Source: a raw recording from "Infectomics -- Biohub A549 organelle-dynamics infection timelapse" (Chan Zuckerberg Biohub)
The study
Live A549 human lung adenocarcinoma cells carrying fluorescent reporters are filmed on the Mantis label-free and light-sheet microscope in three conditions: uninfected, dengue virus (MOI 5) and Zika virus (MOI 5), with 81 fields each. Fields of one well can overlap, so they are not independent replicates.

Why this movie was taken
It is one field of the dengue well, from a collection made to follow cells over time after infection; it was not chosen for what it shows. Left panel: fluorescence, green = CAAX-mScarlet (plasma membrane), magenta = H2B-IFP (nucleus). Right panel: label-free phase of the same field, one plane. There are 11 frames, 120 min apart, from 5 h to 25 h after infection (taking the archive's 'hours post perturbation' as the first frame); 0.260 µm per pixel. Virus was added before filming. No channel reports which cells are infected. Fluorescence is a projection that may not span the cells' whole depth, shown at gamma 0.7 with fixed contrast; the brightest parts can saturate. Bleaching, drift and focus are not corrected.

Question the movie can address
Do the shape, membrane, nuclei, number or phase texture of the cells change between 5 h and 25 h in the dengue well, and how does this compare with the uninfected and Zika wells?

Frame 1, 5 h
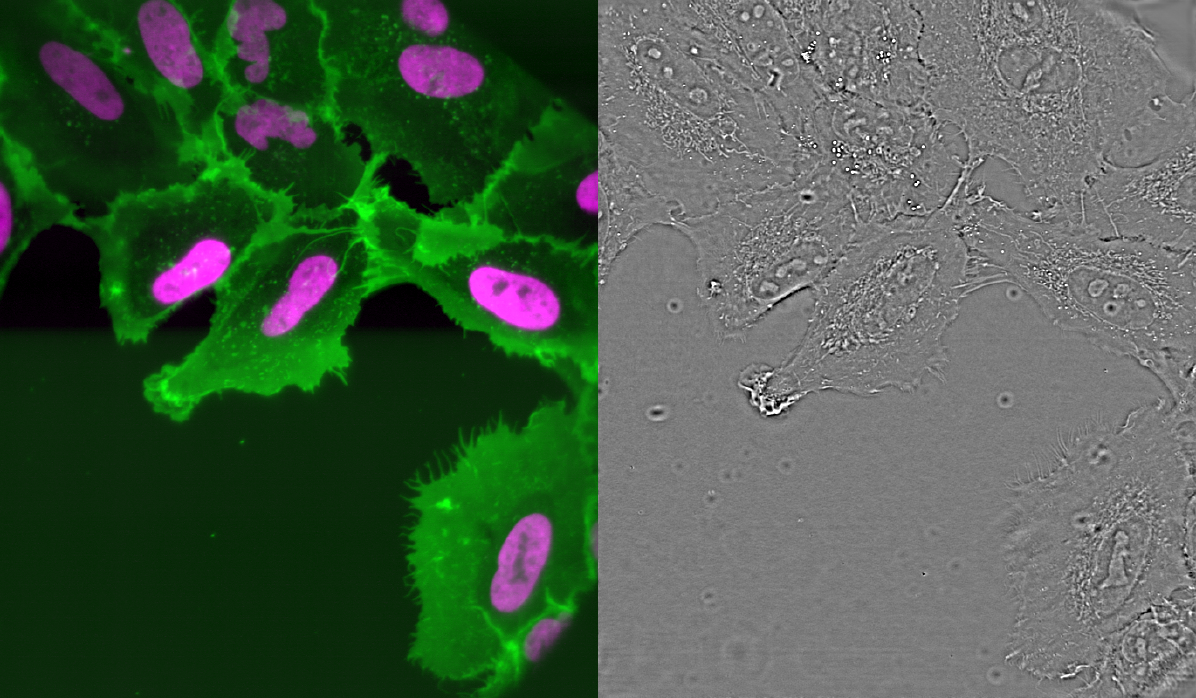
These A549 cells are lung epithelial cells at the margin of a patchy sheet, where they hold their neighbours on one side and crawl over open substrate on the other. CAAX-mScarlet, a lipid-anchored reporter, marks the plasma membrane, and H2B-IFP marks chromatin. In other work, dengue enters by endocytosis, uncoats from acidified endosomes and copies its RNA on remodelled ER membranes near the nucleus, with progeny usually released from about half a day onward. At 5 h, cells that took up virus would probably be translating and beginning replication, but nothing here identifies them.

The cells are attached and well spread. CAAX outlines broad lamellae with spiky filopodia or retraction fibres at free edges, while thin processes and overlapping membrane join neighbours around small gaps. Intracellular CAAX puncta are probably endosomal or secretory membranes. Most nuclei are smooth ovals with H2B-poor nucleoli, and phase shows granular organelles clustered around them. Two cells in the sheet have lobed nuclei, and refractile granules, possibly lipid droplets or vesicles, crowd around at least one. Irregular nuclei occur in uninfected A549 cells too, so they cannot be assigned to dengue. No cell is clearly rounded up or in mitosis, making this a largely healthy-looking baseline for later change.

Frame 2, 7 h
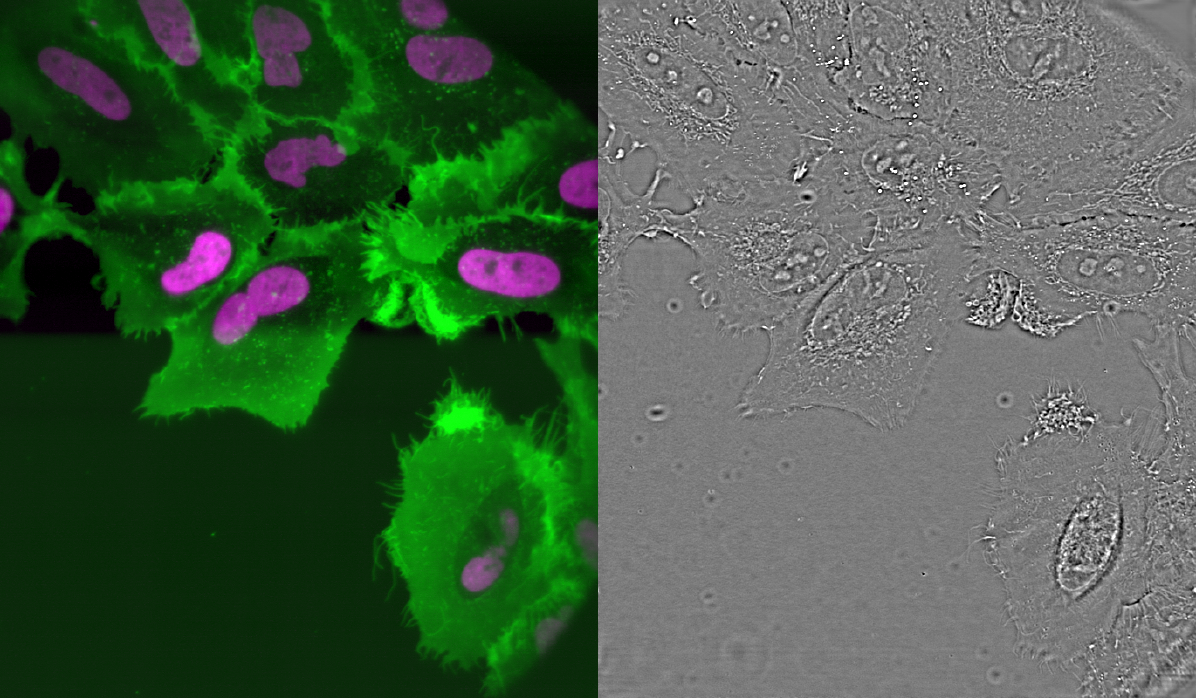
The marginal cells are remodelling their protrusions and contacts, as motile A549 cells do with or without virus. The central leading cell has lost its ruffled tip and spread into a broad, smooth lamella, probably by Arp2/3-driven actin assembly, and its connection to the right neighbour has changed. Where the two met, that neighbour now has dense CAAX-bright folds and spikes, granular in phase, consistent with ruffling or retraction that stacks membrane. The separate cell has a similar bright, spiky tuft. The sheet's central gap has nearly closed while contacts loosen at its left edge.

The leading cell's nucleus has become waisted, probably under cytoskeletal forces, though overlapping lobes are possible. In the separate cell, H2B now fills only part of the nucleus, yet phase still outlines a whole, coarsely textured oval; incomplete depth coverage is likelier than chromatin loss. No cell has clearly died or entered mitosis, and none of these changes identifies dengue infection.

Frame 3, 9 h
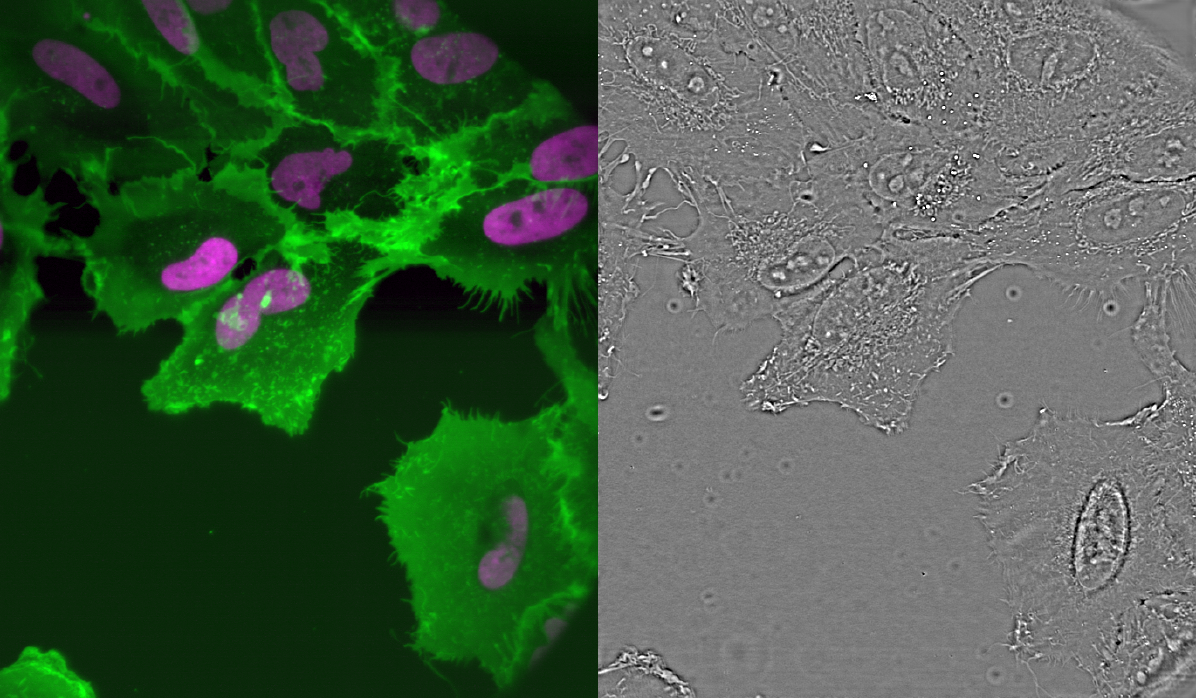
The marginal cells are turning ruffling, retracting edges back into contacts and spread fronts. The right neighbour has lost its dense CAAX folds: its membrane now interdigitates with adjoining cells, and its free edge carries a thin fringe of filopodia or retraction fibres. A smooth concave edge joins it to the leading cell, suggesting tension, perhaps borne by an actin cable. The separate cell has also lost its tuft, so both tufts were reversible remodelling rather than progressive injury.

The leading cell has barely advanced, and its lamella has gone from smooth to studded with CAAX puncta and short streaks. Larger bright CAAX patches overlie its still-waisted nucleus. These are probably microvilli or small dorsal folds plus endosomal or Golgi-associated membrane; a projection cannot separate surface from interior. Dengue could alter trafficking, but one motile cell does not show that.

The separate cell's H2B remains partial within a whole phase-defined nucleus, still favouring incomplete depth coverage. No death or mitosis is evident.

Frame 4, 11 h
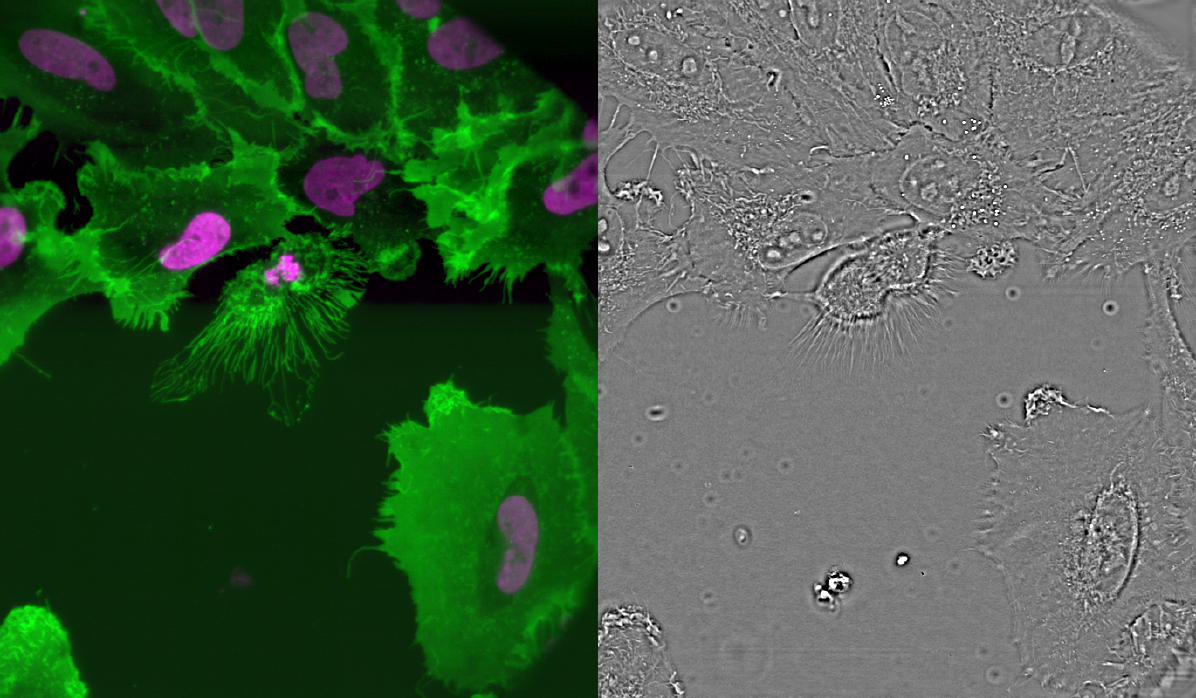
The leading cell has abandoned its spread state, most likely to divide: its body has contracted toward the sheet and its chromatin has condensed into one bright, irregular H2B mass about 11 µm long. Short projections resembling chromosome arms stick out from the mass, as in prometaphase or an uneven metaphase plate. Long CAAX-labelled retraction fibres fan out toward the former lamella margin, so adhesions there held while the membrane withdrew. The body is two-lobed in phase, with the chromatin at the waist between the lobes, but its outline is continuous, with no cluster of refractile blebs and no scattered H2B beads. Those absences make apoptosis with pyknosis the weaker alternative, although one frame cannot exclude it. Neither outcome identifies dengue infection.

The cell's contact with the right neighbour has parted, replacing the concave edge with ruffled, spiky membrane. A granular CAAX-positive body between them may be a bleb, fragment or ruffle. The separate cell has a new ruffled tuft, while its H2B fills more of its nucleus, again favouring depth coverage over chromatin loss. Refractile debris with faint H2B in the open space probably came from a dead cell elsewhere.

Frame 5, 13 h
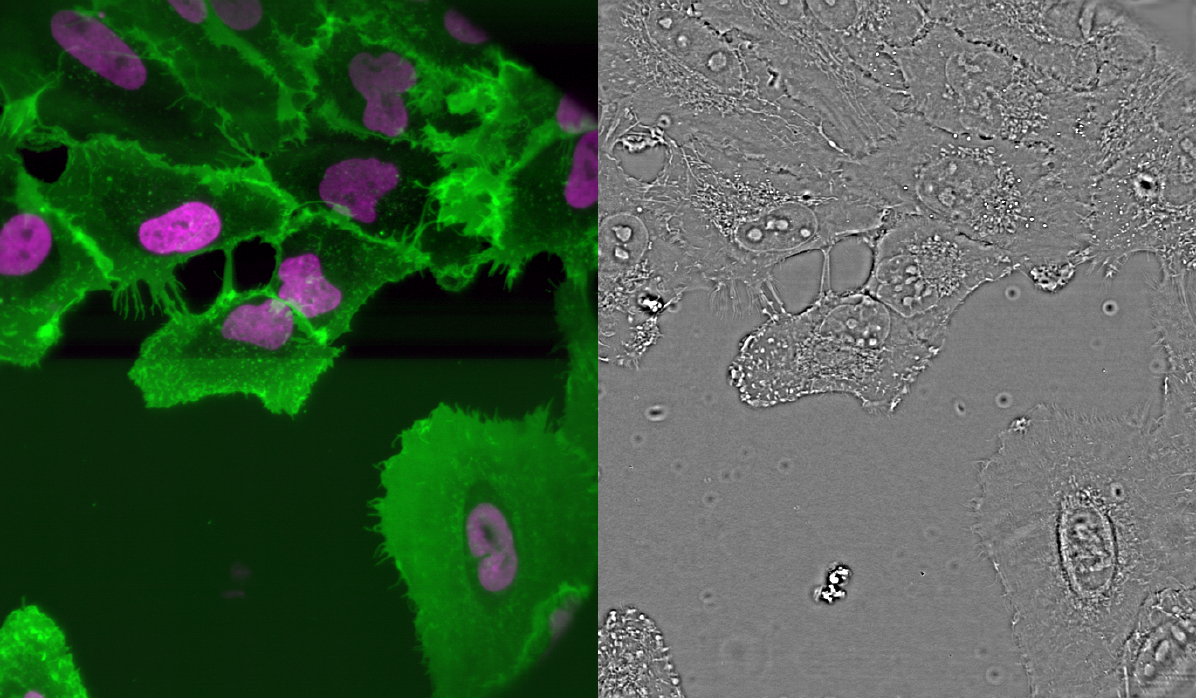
The leading cell has almost certainly divided: where one contracted body held a single H2B mass, two well-spread cells now sit side by side, each with a decondensed nucleus and a CAAX-bright border between them. At 11 h the chromatin still lay as one mass at the waist of the two-lobed body, so the chromosomes had probably not yet separated and the waist need not have been a cleavage furrow. Anaphase, cytokinesis and respreading would then all fall within these two hours, though no frame shows them.

Both daughters have rebuilt interphase structure, including nucleoli visible in phase. The outer daughter's lamella covers much of the ground that the retraction fibres spanned; in other work such fibres guide spindle positioning and carry a memory of the interphase shape (PMC7614879). Thin CAAX tethers still bridge gaps to the left neighbour, while the inner daughter has rejoined cells on its right. One daughter nucleus is lobed, which may reflect its waisted parent or reassembly after mitosis.

The separate cell has lost its tuft again. If the dividing cell was infected, infection had not blocked division.

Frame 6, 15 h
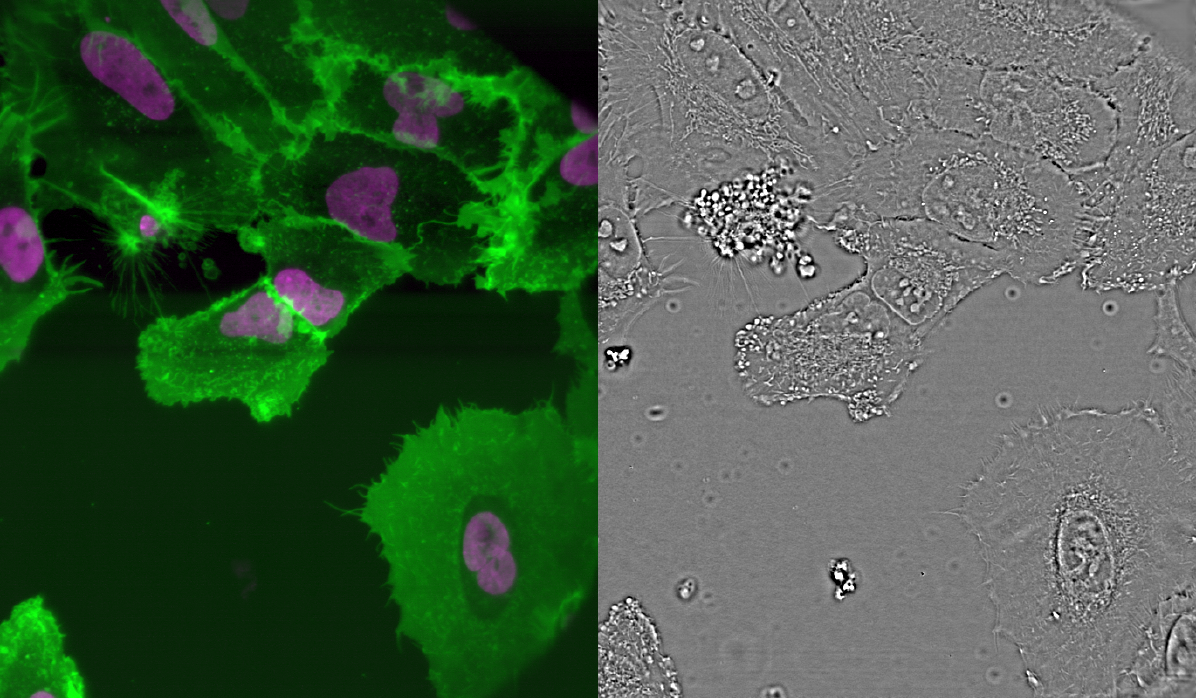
The left neighbour is dying, most likely by apoptosis. At 13 h it was spread, with a smooth, H2B-bright nucleus; now its body is a cluster of refractile blebs, its H2B is reduced to a clump about 7 µm long, and CAAX-lined vesicles lie detached beside it. The leading cell also collapsed before dividing, but without such blebbing and with a larger chromatin mass, so death is well supported here. In apoptosis generally, caspase-activated ROCK1 drives actomyosin contraction and blebbing while chromatin condenses; caspase activity is not reported here. Radiating retraction fibres show that adhesions outlasted the withdrawing body.

The tethers to the outer daughter are gone, and the gap has widened without yet being covered by neighbours. Both daughters remain spread and joined along a CAAX-bright border. Fifteen hours would be early for dengue killing: in one A549 study at the same MOI, virus output peaked by 24 h, but death became prominent only at 48 h (PMC3817122). Early infection, culture or imaging stress and chance all remain possible, and one death cannot decide between them.

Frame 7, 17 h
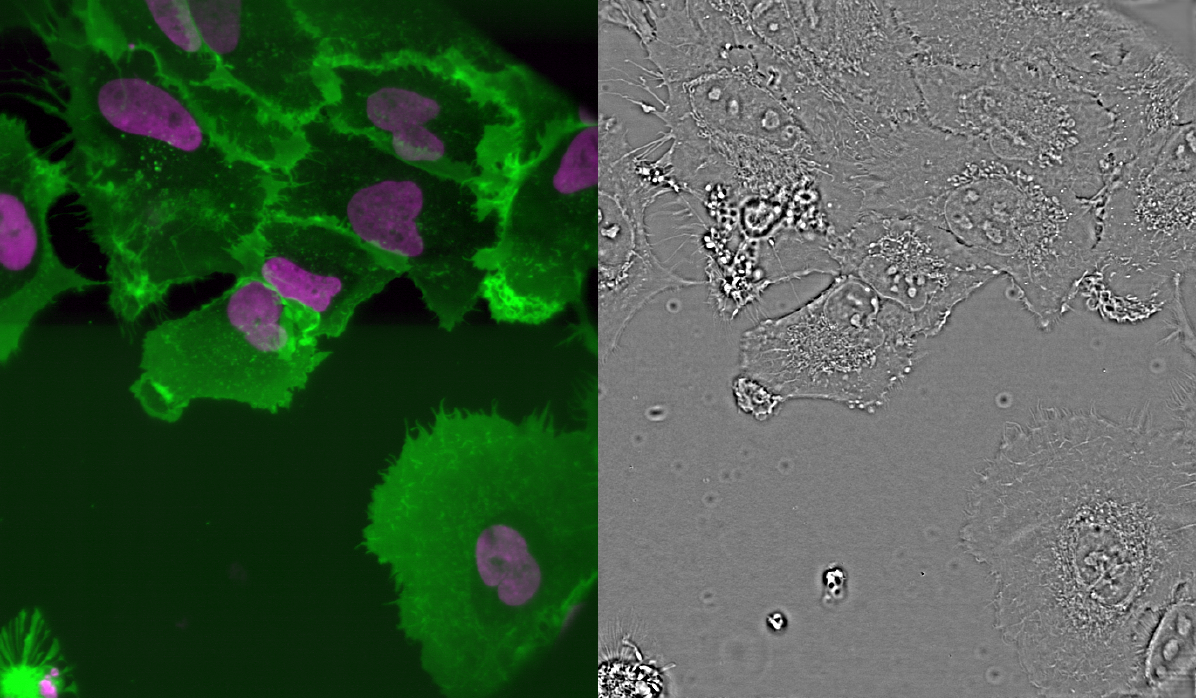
The sheet is closing over the dying cell's place: neighbouring epithelium has spread CAAX-labelled lamella through most of the gap, leaving only a narrow opening beside the outer daughter. The corpse has not been cleared. Refractile granules and a round, ring-edged body persist in phase, and a very faint H2B smudge still lies at the round body. The chromatin has therefore probably been degraded, diluted or lifted away from the imaged depth, rather than simply lost. This supports death at 15 h. Neighbours may be engulfing fragments, and CAAX puncta lie nearby, but uptake itself is not visible.

A second cell, at the lower-left edge, has contracted onto radiating retraction fibres, with bright, lumpy H2B including a small separate bead, and a granular, refractile body. Apoptosis is plausible, but the cell is cut off by the field edge and the earlier division also began with contraction, so mitosis remains possible.

Both daughters persist, now with folded CAAX membrane at their border, while the outer one has moved its ruffling to the opposite end of its lamella. Their survival alongside one death shows varied cell fates, not which cells carry dengue.

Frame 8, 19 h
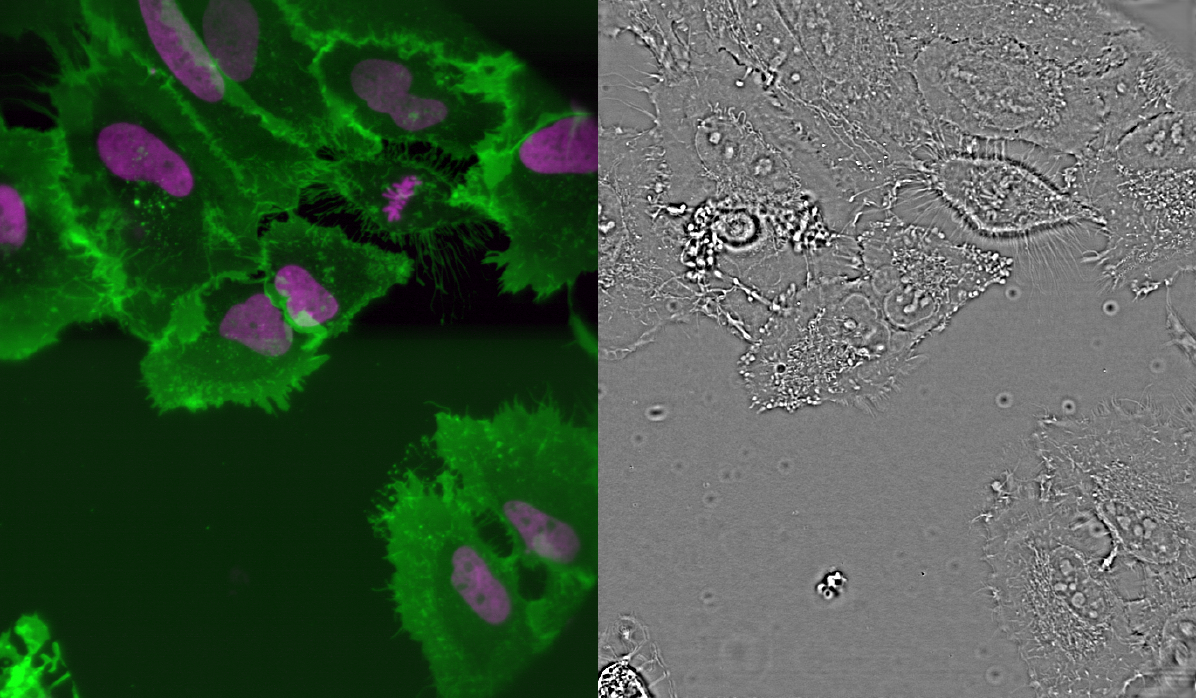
The epithelial cell behind the inner daughter has entered mitosis. Its smooth interphase nucleus of 17 h has become a compact H2B plate with projecting chromosome arms, fitting late prometaphase or metaphase. The body has drawn into a lens shape, leaving CAAX-labelled retraction fibres around it and opening gaps to its neighbours. The fibres probably keep adhesion sites for respreading.

The separate cell has very probably divided too: its single bilobed nucleus of 17 h has been replaced by two smaller interphase nuclei in its territory, in cells joined by thin CAAX bridges, while puncta mark the abandoned old margin. No mitotic stage was caught. A neighbour moving in does not explain the second nucleus, because the island's other cell is still at the field corner, where its nucleus shows in phase.

Neighbours have nearly sealed the gap beside the outer daughter. Refractile remnants, including a round body with faint H2B, persist over this cell layer, but engulfment is unproven. The lower-left cell now shows clumped CAAX without visible H2B, favouring death, though the field edge hides much of it. Division is continuing in the dengue well, but these cells' infection status is unknown.

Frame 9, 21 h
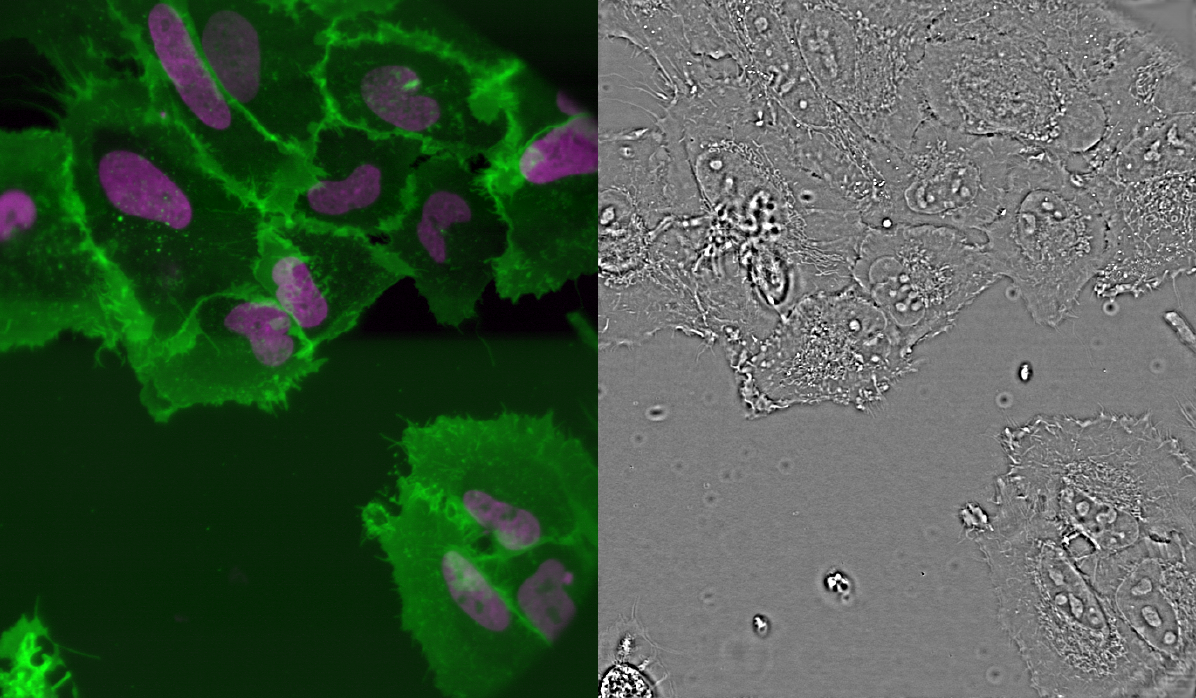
The epithelial cell behind the inner daughter has completed division: its metaphase plate has been replaced by two decondensed nuclei in separate, flattened cells. Anaphase and cytokinesis fell between frames. Both nuclei are curved, as often happens when an envelope reassembles around an arc of chromosomes, and nucleoli are already visible in phase. The new daughters have respread over the ground spanned by retraction fibres, one reaching the free margin, and CAAX-bright, probably overlapping contacts have closed most of the gaps. As at 13 h, division and respreading fit within two hours.

The older daughters remain spread, although the outer one's nucleus is more deeply lobed. In the separate island, the corner neighbour has shifted fully into view, its nucleus carrying a small H2B-positive bleb or micronucleus. It now lies beside the two cells that replaced the separate cell, so the island holds three. The bleb distinguishes it from both, which supports division rather than migration as their origin. The lower-left cell is still clumped and granular four hours after contracting, which favours death over mitosis. The refractile remnants have rearranged but not cleared, and one body still carries faint H2B.

